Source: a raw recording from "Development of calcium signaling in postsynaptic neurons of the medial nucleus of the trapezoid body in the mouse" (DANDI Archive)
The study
The authors image calcium in neurons of the medial nucleus of the trapezoid body (MNTB), an auditory brainstem relay driven by the calyx of Held, in slices from mice aged one day to three weeks (hearing onset is about day 12), while giving transmitter receptor agonists or trains of electrical stimuli.

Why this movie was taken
It is one of many recordings across ages and stimuli; here AMPA, an agonist of AMPA-type glutamate receptors, is applied to a slice from a postnatal day 21 mouse (sex not recorded). Widefield fluorescence of GCaMP, brighter when calcium rises. Left: fluorescence at fixed contrast, not corrected for bleaching. Right: change from each pixel's level in the first 40 s, roughly corrected for bleaching (black -3.1%, dark grey none, white +9.2%), smoothed, background not subtracted. Motion is not corrected: paired light and dark edges suggest tissue movement, slowly darkening cells may be bleaching, and horizontal bands or uniform shifts may be optical. 100 frames, about 6 s apart, 0 to 595 s (every second raw frame, pixels binned 4x4). Scale, and time and dose of AMPA, are not recorded. Nobody chose this recording for what it shows; it may be uneventful.

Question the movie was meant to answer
Does calcium in MNTB neurons at this age change when AMPA is applied, and if so, when and in which cells?

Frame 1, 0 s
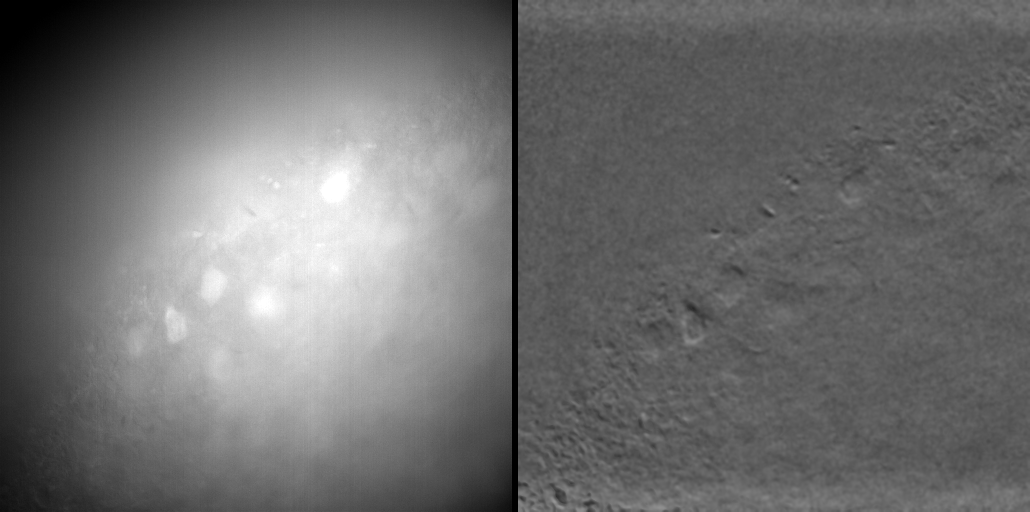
The movie shows principal neurons of the MNTB: compact, rounded cells that each normally receive one giant glutamatergic terminal, the calyx of Held. In the intact brainstem, calyceal glutamate opens AMPA receptors, the neuron fires with very precise timing, and it inhibits its targets with glycine. By postnatal day 21, past hearing onset, other work shows that these receptors have switched toward fast-gating GluA4 (PMC6961283), and that Kv3 potassium channels in the postsynaptic membrane (PMC9110028) help keep spiking brief. Bath AMPA bypasses the calyx and depolarises the neuron directly. Calcium could then enter through voltage-gated channels or calcium-permeable AMPA receptors, against pumps, exchangers and buffers that clear it. The experiment asks how much calcium still rises at this mature age.

For now the neurons appear to be at baseline. About half a dozen GCaMP-filled somata stand out from diffuse fluorescence of deeper tissue. One is the brightest, bright enough to saturate the display, but a blurred soma farther from the slice edge and two sharper neighbours, one round and one angular, are not far behind. Expression, resting calcium, depth and health could all set these differences; a single frame cannot separate them. The blurred cells lie outside the focal plane, probably deeper. Relative to the first 40 s, no soma is filled with a calcium increase; the paired light and dark rims around several cells indicate slight tissue drift instead.

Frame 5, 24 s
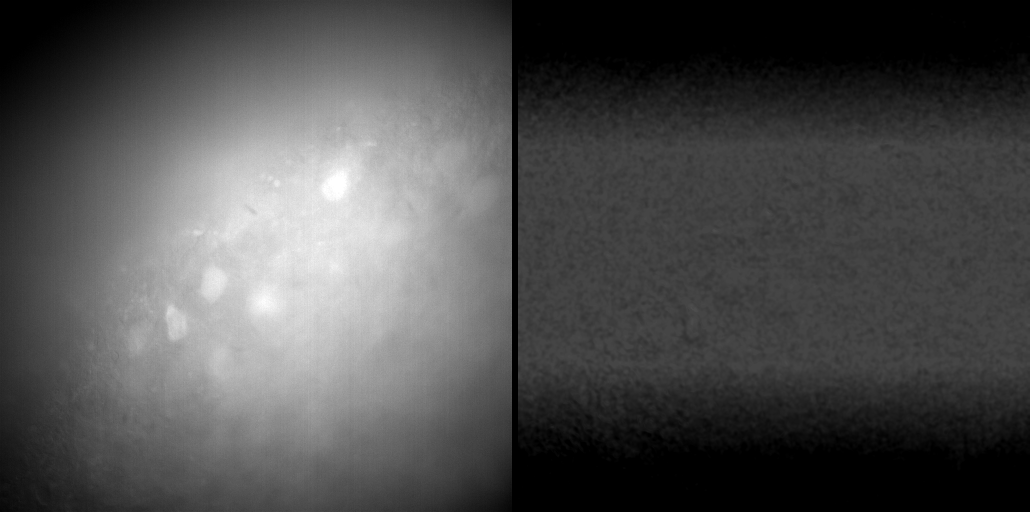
The principal neurons remain at rest: over these 24 s no soma fills with a calcium increase, and the brightest cell keeps the same relative brightness as its neighbours. Whether AMPA has reached the slice yet is unknown, so this is best treated as baseline rather than as a failure to respond.

The light and dark rims around the angular cells and along the nearby tissue fade by about 18 s. This supports the earlier reading of slow drift, with the tissue passing through its average position for the reference period, and argues against calcium changes at cell edges. The abrupt darkening across the top and bottom of the field at 24 s ignores cell and tissue boundaries, so it is optical, not a fall in calcium. Somata in the middle band can still be judged, and they show neither synchronous activation nor an isolated transient. Single spikes could still go unseen at this sampling rate, because their calcium signals may be small and brief.

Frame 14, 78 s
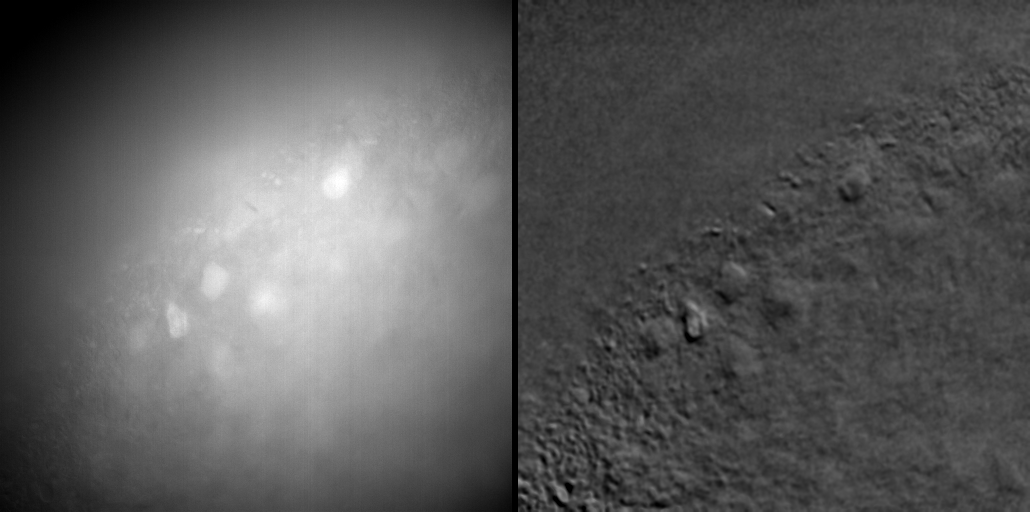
One neuron, the angular cell, gives the first candidate calcium signal at the end of this interval. Between 72 and 78 s its soma brightens abruptly, by roughly a tenth of its excess over the surrounding tissue, most strongly in the half away from the slice edge. The round soma, the brightest soma and the texture around them do not change with it, so a shift in position or focus is unlikely; a modest calcium rise in this one cell is the likeliest reading. Whether AMPA, spontaneous activity or poor health caused it cannot be told, because the application time is unknown.

The other principal neurons show no convincing response, and the slice keeps drifting. Between 36 and 72 s light and dark edges strengthen together around the somata and in the fine tissue texture, and several neurons shift slightly in the same direction. The round soma beside the angular cell has a lighter side paired with a darker one, not a uniform fill, so motion explains it. The blurred, deeper neuron becomes slightly darker, which focus change, displacement or bleaching could each produce. The shared direction favours simple mechanical movement over AMPA-driven swelling. The return of the dark bands at 42 and 48 s, and their loss by 60 s, confirms that they are optical.

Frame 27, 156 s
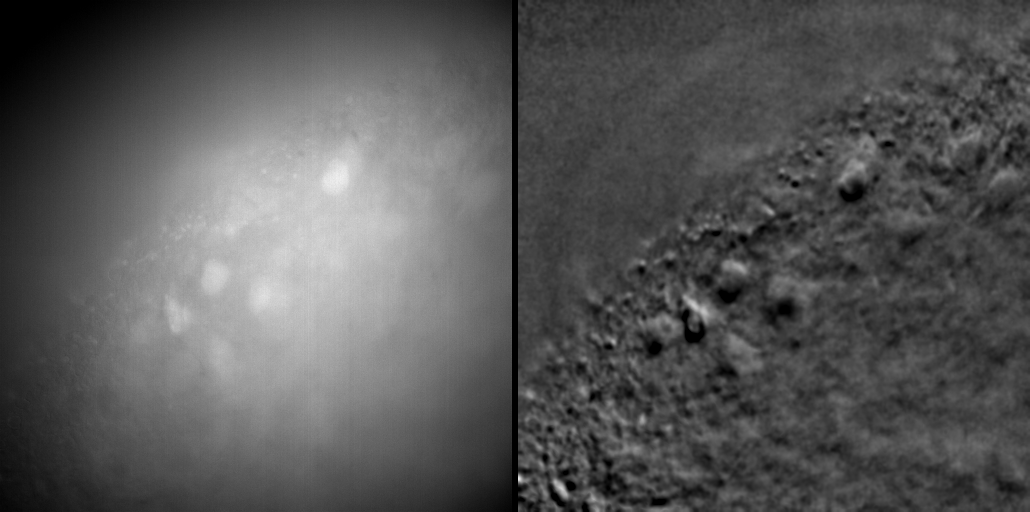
The angular neuron's brightening peaks at 84 s and then fades over about a minute. It is back near its earlier contrast with the tissue by about 150 s. An abrupt rise and slow decay confined to one soma fits a modest calcium transient, with pumps, exchangers and buffers restoring the resting level; bleaching or drift would not reverse a sudden rise in one cell. Its outline also softens through this interval, so the later part of the fade may include loss of focus. No other soma shows a comparable rise.

The tissue also keeps drifting toward the slice edge. The brightest soma, its round neighbour and the deeper neuron each become lighter on the side toward the edge and darker on the opposite side, and these pairs strengthen from 102 s onward. The deeper neuron's dark patch now has a lighter partner, so displacement explains part of the darkening noted earlier. This neuron also loses about a sixth of its contrast with nearby tissue while the round neighbour loses none, so it is probably leaving the focal plane as well. Diffuse fluorescence falls by 102 s, stays low through 132 s, and partly recovers by 156 s. The dip includes the cell-free region beyond the edge, so it is optical rather than calcium extrusion.

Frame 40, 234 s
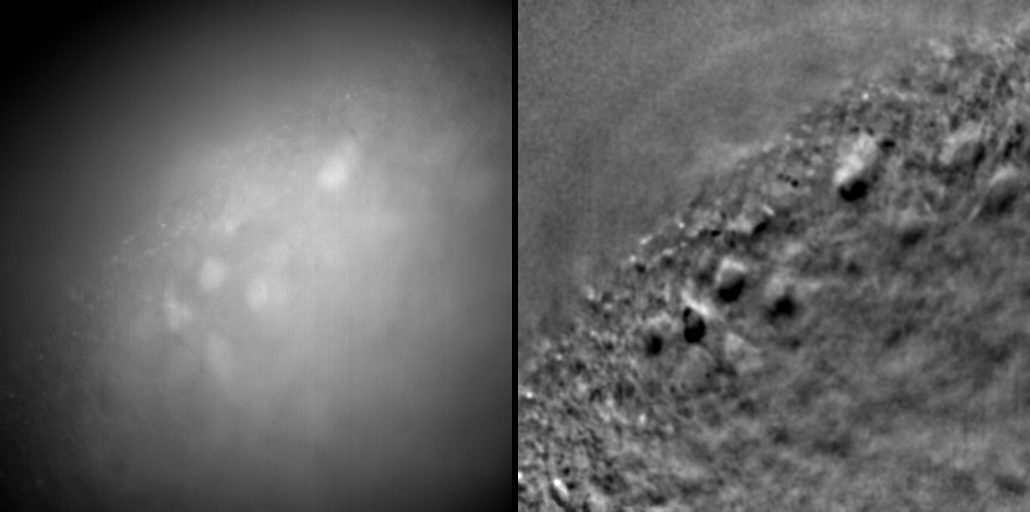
The principal neurons show no clear new calcium response; the main event is a brief, large change in the depth being imaged. It begins by 186 s, when the blurred neuron sharpens. At 192 s the brightest soma and the round and angular cells dim and blur and the fine surface texture softens, while the blurred neuron becomes a compact bright body and a faint cell beyond the angular one becomes rounder and clearer. By 198-204 s each has nearly regained its former appearance. Opposite changes in cells at different depths fit a shift in focal plane, and a calcium transient in the blurred neuron alone would not explain its neighbours' blurring. Another blurred, elongated soma near the angular cell fades rather than sharpening, so the blurred cells lie on both sides of the focal plane and which is deeper remains a guess. Refocusing or a disturbance during solution exchange are possible causes, but neither dates the AMPA.

Afterward, the light and dark sides of the brightest soma and its round neighbour strengthen through 234 s, so displacement continues. The brightest soma's light side grows, but its dark partner remains, so this is not convincing calcium entry. Modest calcium rises could still be masked.

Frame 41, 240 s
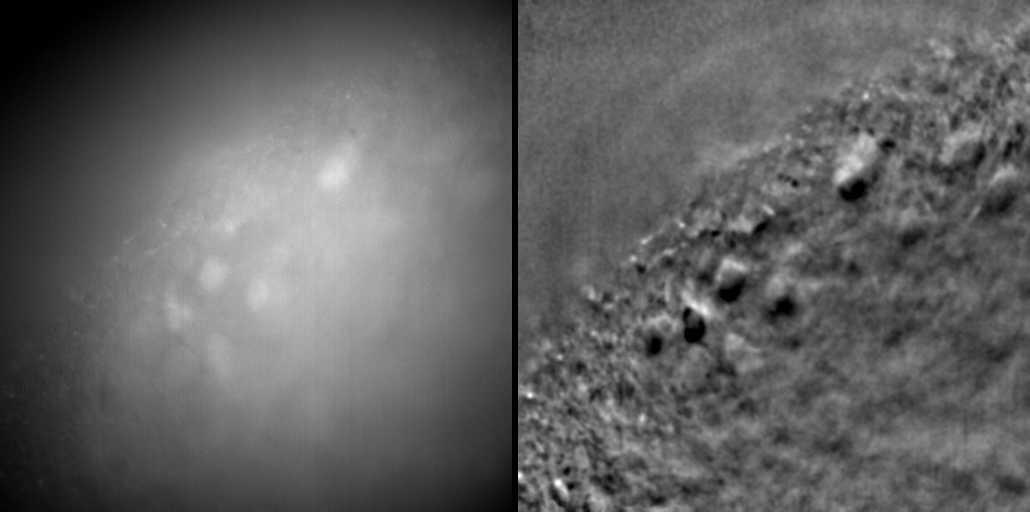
The principal neurons did not visibly change over these 6 s. Each soma keeps the same paired light and dark sides, including the brightest cell, its round neighbour and the deeper neuron, so the slice stays displaced from its starting position but barely moves within this interval. No cell fills with a calcium increase.

The tissue on the side away from the slice edge darkens very slightly, but its fine texture is preserved and the change crosses neuropil and cells alike. That is within the illumination flicker seen earlier, and says nothing about calcium clearance.

A strong, sustained AMPA depolarisation would probably raise calcium across whole somata within one or two frames, and that is absent here. Either AMPA has not arrived in effective amounts, or these mature neurons limit or buffer calcium entry well enough to keep it below what this displaced image can reveal; the frames cannot decide between them.

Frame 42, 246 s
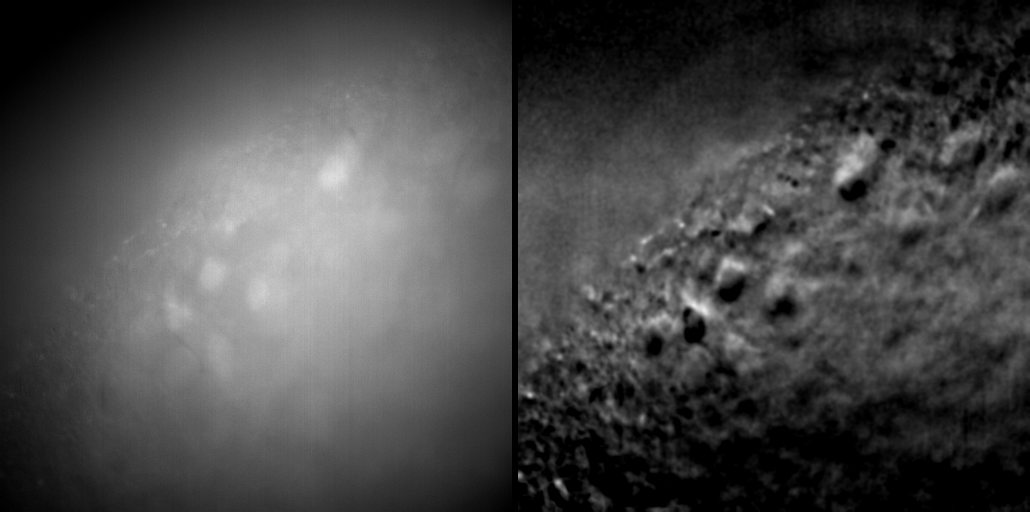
The principal neurons did not visibly change over these 6 s. The brightest soma, its round neighbour, the angular cell and the deeper neuron keep the same paired light and dark sides, so the slice holds its displaced position and no cell fills with a calcium increase.

The broad darkening at the top and bottom of the field is the optical banding seen at 24, 42 and 48 s. It crosses the slice edge into the region beyond, where no neurons are visible, and the fine tissue texture persists beneath it where it is not too dark to see. Calcium extrusion, or inhibition of resting activity, should follow cells and neuropil rather than ignore the tissue boundary. Most of the recognisable somata lie in the less affected middle, so the absence of a large response there still holds, but small changes in tissue under the bands cannot be judged in this frame.

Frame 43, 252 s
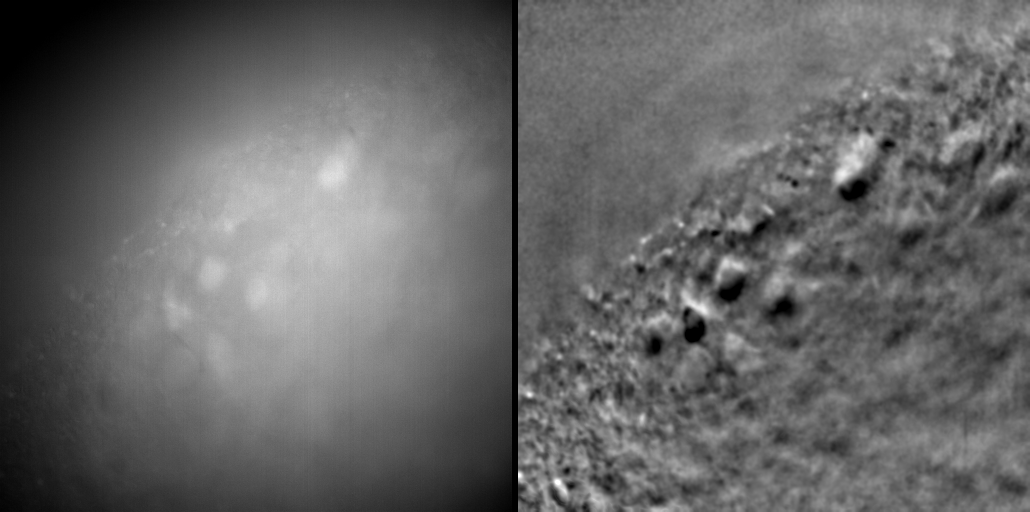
The principal neurons did not visibly change over these 6 s. The brightest soma, its round neighbour, the angular cell and the deeper neuron keep the same paired light and dark sides, so the slice is still displaced and no cell fills with calcium signal.

The tissue that lay under the dark bands returns to about its starting level, as does the cell-free region beyond the slice edge. This recovery confirms that the darkening was optical, and the brightening should not be read as calcium entry into the neuropil. With the bands gone, the deep tissue away from the edge can be judged again: it shows the same fine, mottled texture, and no new rounded body has appeared there that would suggest a neuron activated during the masked frame. A large, lasting AMPA response is therefore still absent across the visible slice, though small rises within the displaced somata remain undetectable.

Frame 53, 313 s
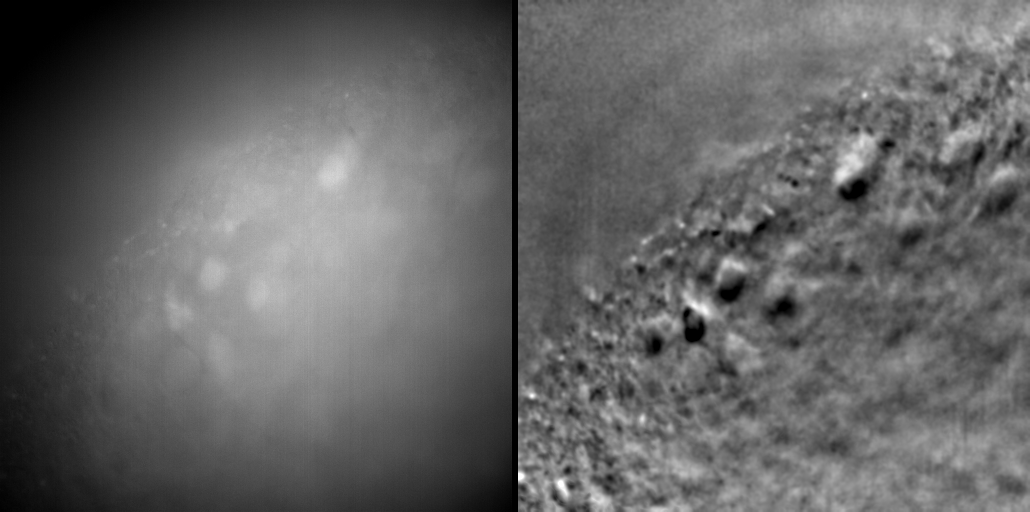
The principal neurons show no calcium rise over this minute, and the slice now stays nearly still. The brightest soma, its round neighbour, the angular cell and the deeper neuron keep almost the same light and dark sides throughout. This steadiness makes the negative result stronger than before: with displacement nearly constant, a new, sustained calcium rise of several percent should lighten a whole soma and shrink its dark side, and none does. A rise that had already plateaued during the earlier drift could still be hidden, as could transients shorter than the sampling interval.

Deep tissue darkens slightly by 282 s, lightens by 301 s and returns by 313 s. Neuropil and somata change together and no cell stands out, so illumination flicker is likelier than a wave of network activity. If AMPA is present, receptor desensitisation or strong potassium currents could be limiting calcium entry, but that remains a guess without an application time.

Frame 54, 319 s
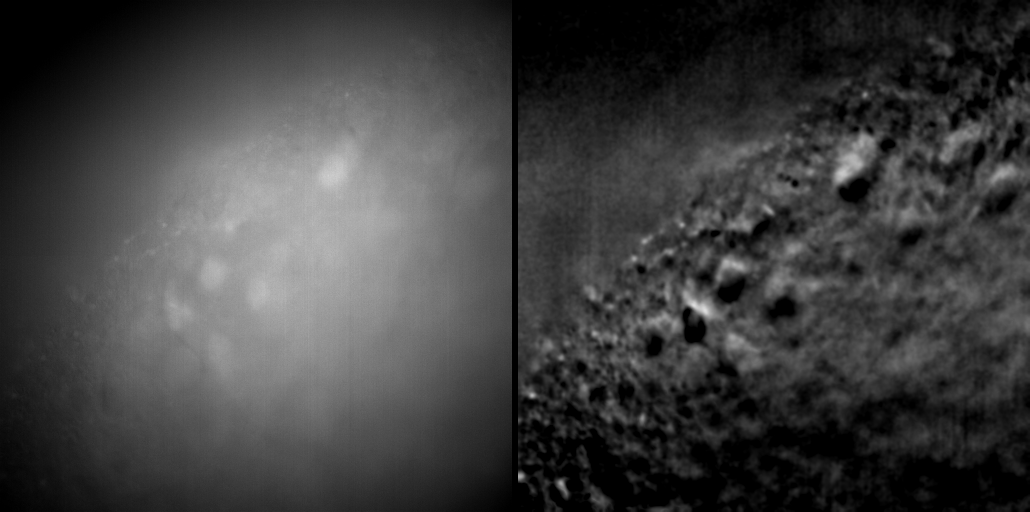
The principal neurons did not visibly change over these 6 s. Fluorescence falls across the whole field, most at the top and bottom but this time also through the middle. It includes the cell-free region beyond the slice edge, so dimmer illumination or detection explains it better than calcium extrusion or a network-wide drop in activity. Fine tissue texture also stays in place, which argues against another focus shift.

The brightest soma, its round neighbour and the angular cell keep their paired light and dark sides and remain about as distinct from nearby neuropil. The deeper neuron's dark patch looks blacker only because its surroundings dimmed too, so it should not be read as that cell clearing calcium. A strong response confined to somata should still stand out against this shared dimming, at least in the middle of the field, and none does. Small rises, and any signal in the darkest tissue, cannot be judged here.

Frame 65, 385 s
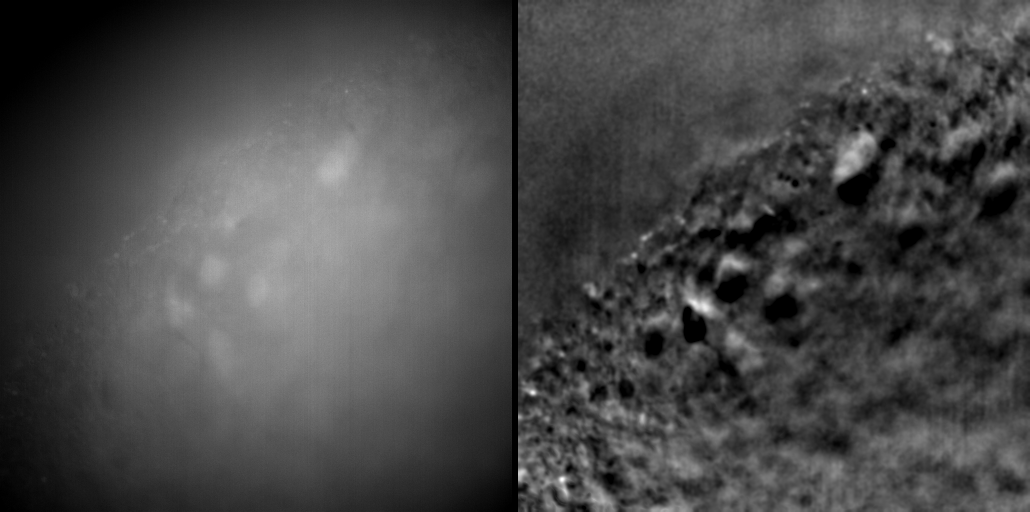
The principal neurons still show no clear calcium rise. The slice, nearly still for over a minute, resumes its drift toward the edge from about 325 s and moves by roughly a tenth of a soma diameter by 385 s. The dark sides of the brightest soma, the deeper neuron and a neuron farther along the slice enlarge accordingly. The brightest and round somata also begin to lose contrast with nearby tissue, so defocus and bleaching probably add to the displacement.

Fluorescence falls through the middle of the field by 331 s, wavers, is low again at 373 s and partly recovers by 385 s. The fall reaches the cell-free region beside the slice at the same level, while tissue farther down dims less. It therefore fits another optical band better than AMPA-driven inhibition or calcium clearance, and the recovery should not be read as calcium entry. During the dimming, the light side of the brightest soma stands out more while its dark side merges with darkened neuropil. Both sides are distinct again at 385 s, so the cell did not fill with calcium. A large, lasting somatic response remains absent, but this band crosses most of the recognisable neurons, so small rises could be hidden.

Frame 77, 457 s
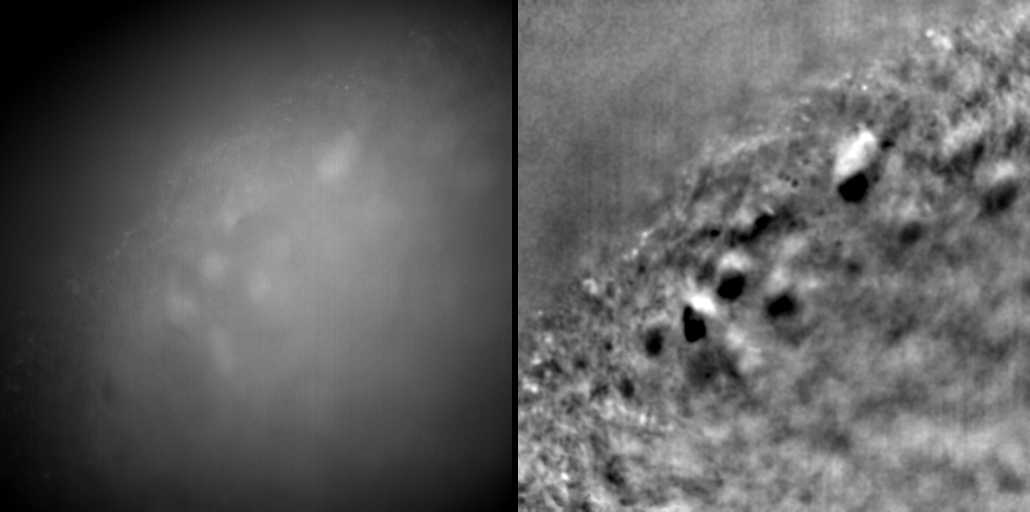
One faint, round cell between the angular and elongated somata loses its fluorescence in this interval. It had been a smooth disc slightly brighter than the tissue around it. Its signal has begun to fall by 391 s, matches its surroundings by about 403 s and is darker than them by 409 s; its outline then dissolves, and it does not recover. Neighbouring somata make no such abrupt change, so a focus shift or shared dimming does not explain it. Loss of indicator through a failing membrane is a reasonable guess; a fall in calcium or the cell's own collapse or sinking are alternatives. Nothing here ties it to AMPA.

No principal neuron shows a distinct calcium rise. Fluorescence across the field peaks near 403 s, falls to a low at 421-427 s, then climbs to 457 s. Neuropil, somata and the cell-free region beyond the edge brighten together, so illumination flicker remains likelier than AMPA-driven calcium entry, although light scattered from deep tissue means a diffuse neuropil response is not fully excluded. The slice keeps drifting toward its edge by about a tenth of a soma diameter per minute. The brightest soma, its round neighbour and the deeper neuron keep dark sides beside lighter ones, so none has filled with calcium.

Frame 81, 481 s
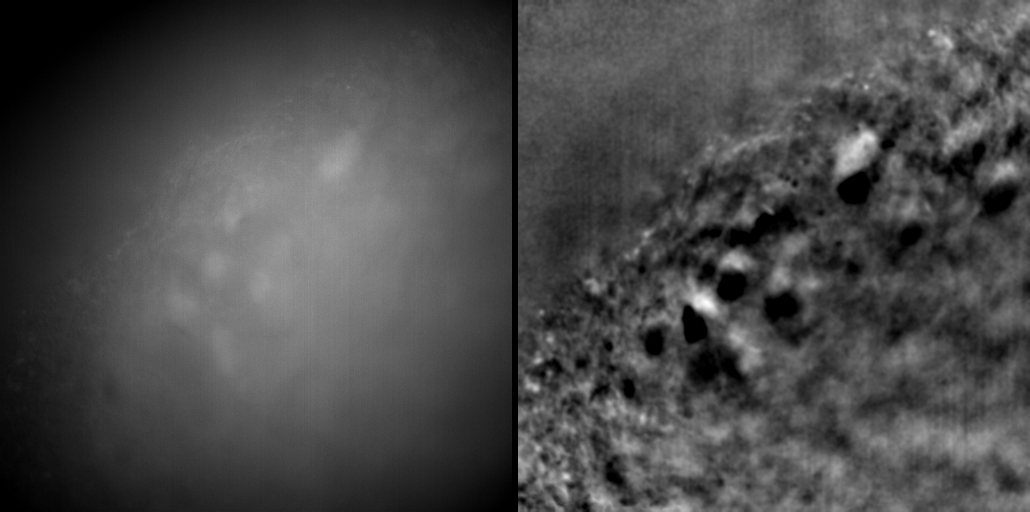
The principal neurons still show no calcium rise of their own, and the slice-wide brightening reported at 457 s now reverses. Fluorescence peaks at 463 s, then falls by 469 s and further by 475 s, staying low at 481 s. Neuropil, somata and the cell-free region beyond the edge dim together, while the deep tissue farthest down dims less. Recovery from an AMPA response should be strongest in cells and neuropil, so this loss on both sides of the slice edge weakens the diffuse-response possibility and favours uneven illumination flicker.

The brightest soma's light side fades with its surroundings, so its earlier strengthening was mostly shared brightening. The dark sides of the deeper neuron and of neurons farther along the slice look larger and blacker mainly because the field dimmed; they mark where the cells started, so their fixed position says nothing about whether the cells still move. The slow drift continues underneath. A small soma nearer the slice edge, between the brightest soma and the round one, becomes easier to distinguish; its change is gradual, so approach to focus is likelier than calcium entry. A strong response confined to somata remains absent, though small ones could be hidden.

